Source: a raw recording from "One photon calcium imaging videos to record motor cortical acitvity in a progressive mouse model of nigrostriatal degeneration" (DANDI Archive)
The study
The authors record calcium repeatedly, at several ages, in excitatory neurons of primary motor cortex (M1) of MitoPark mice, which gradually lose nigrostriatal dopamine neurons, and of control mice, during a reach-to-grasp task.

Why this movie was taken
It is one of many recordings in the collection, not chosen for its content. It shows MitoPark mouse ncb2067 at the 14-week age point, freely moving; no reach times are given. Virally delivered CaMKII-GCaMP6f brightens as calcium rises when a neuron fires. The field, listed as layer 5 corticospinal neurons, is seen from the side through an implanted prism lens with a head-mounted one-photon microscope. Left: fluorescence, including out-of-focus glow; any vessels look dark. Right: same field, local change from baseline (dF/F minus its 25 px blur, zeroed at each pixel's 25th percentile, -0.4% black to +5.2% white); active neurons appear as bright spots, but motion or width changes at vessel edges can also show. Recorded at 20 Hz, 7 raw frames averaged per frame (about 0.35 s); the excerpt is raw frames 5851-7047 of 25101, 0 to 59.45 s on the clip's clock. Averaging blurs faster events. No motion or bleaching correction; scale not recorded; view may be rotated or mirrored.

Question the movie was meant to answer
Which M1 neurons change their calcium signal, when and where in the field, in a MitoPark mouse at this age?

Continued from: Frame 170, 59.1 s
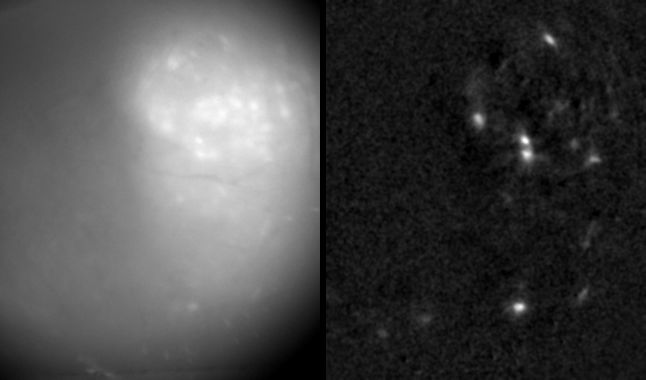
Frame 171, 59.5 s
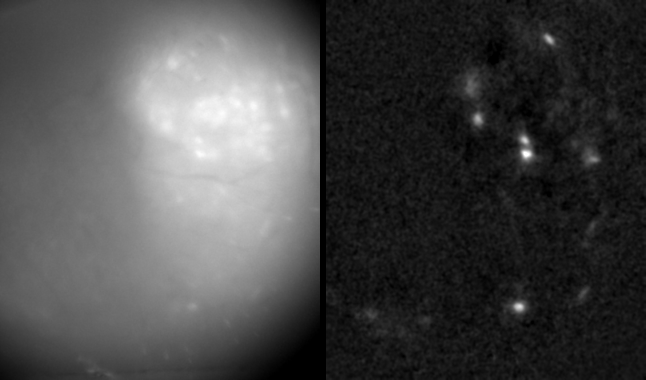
The same sparse set of neurons stays active, and the only clear changes in this third of a second are local. At the vessel-side border, the lower of the two aligned spots still climbs while the upper one weakens. A proximal apical dendrite should not lose calcium while its soma is still gaining it, so two neurons are now somewhat more likely, although one frame cannot settle it. Both outlast the easing motion streaks, which supports real calcium signals.

A soft patch brightens topward of the flank neuron, probably from out-of-focus cells starting to fire, though one frame cannot exclude a focus shift. The flank neuron and the cell at the very top dim slightly, while the compact cell far beyond the vessel holds its calcium.

Across the minute, M1 activity kept changing hands among a few neurons, many of them firing more than once. Without reach times or a matched control recording, that pattern cannot be tied to movement or dopamine loss.

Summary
Layer 5 corticospinal neurons integrate cortical and thalamic input through their dendrites and send M1's output to the spinal cord. Their spikes admit calcium, which GCaMP6f reports. Over this minute typically about six sites were active at a time, with staggered onsets, while most of the labelled cluster stayed near baseline. Brief wider recruitment, to a dozen or more sites, came near 16, 26 and 46 s. Paired neurons flanking the vessel peaked around 16.8 s. One border neuron then stayed at the display ceiling from about 21 to 29.7 s, in two waves (22.0 and 26.6 s), so it probably kept spiking; diffuse fluorescence over the cluster rose with it and peaked near 26 s. A triangular pyramidal neuron followed at 30.1-30.4 s and again at 32.5-32.9 s, its topward process brightening with its soma. The cluster was nearly quiet by 38.5 s. Activity revived in a pyramidal neuron beyond the vessel and in border and upper cells (41-45 s), passed to a neuron just beyond the vessel (46.2 s), then returned to upper cells (48-49 s). The pyramidal neuron strengthened again at 52.8 s, and a scattered set ended the excerpt. Loosely shared, intermittent drive would fit, but no input was recorded.

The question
Partly answered. Compact bright spots show which neurons changed calcium and when: two cells along one cluster edge and an isolated cell far beyond the vessel at 0.0 s; the vessel-flanking pair at 17.5 s; the border neuron and two topward spots at 28.0 s; border, upper and beyond-vessel neurons at 44.1 s; and border, flank, top and far cells at 59.5 s. Changes occurred both in the cluster and beyond the vessel. Some identities remain uncertain: aligned spots may be soma and dendrite, and soft patches may be out of focus. Streaks near 11, 17.5, 37 and 44.1 s coincide with small sideways shifts, well under a cell width. Dark patches far beyond the vessel last for seconds without matching motion, and probably mark sites quieter than usual or slow vessel changes. Nothing here links activity to reaching, age or dopamine loss.

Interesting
1. Several neurons stay bright for seconds, the border neuron for about 9 s. This could reflect persistent input or altered excitability, but single cells also stay bright for 7-9 s in two clips from 14-week control mice, so it is not in itself a sign of dopamine loss. After the plateau, bright cells fall smoothly with time constants of 1.4-4 s, while some small cells take 0.5-1 s. Tapering spikes or slow clearance of a large calcium load would both fit. Prolonged calcium elevation is certain; how long spiking lasts is not. Full-rate deconvolution, cell-targeted electrophysiology and matched controls with reach video would test it.

2. Activity returns to the same sites after long gaps: the isolated far cell at 0, 26 and 54-59 s; both elongated edge cells at 0 s and again at 40-50 s (upper) and 9 and 46 s (lower); the top cell at 29-40 and 52-59 s; and the flank pair at 20-25 and 54-57 s. Most positions agree within about a pixel, so these are probably the same cells. The border spots at 17 and 59 s are offset by more, so they may be neighbours. A limited active pool may be reused. Tracking over the full recording, against shuffled event times, would test for reuse.

3. Topward processes run from several somata and sometimes fade first, suggesting apical dendrites with faster calcium clearance. Orientation is likely. In visual cortex layer 5 neurons, GCaMP6s signals are indeed slower in the soma than in the dendrites [PMC6974354]; here the difference is tentative, because thin processes also reach noise sooner. Two-photon imaging of soma and dendrite, plus histology for depth and corticospinal identity, would test both.

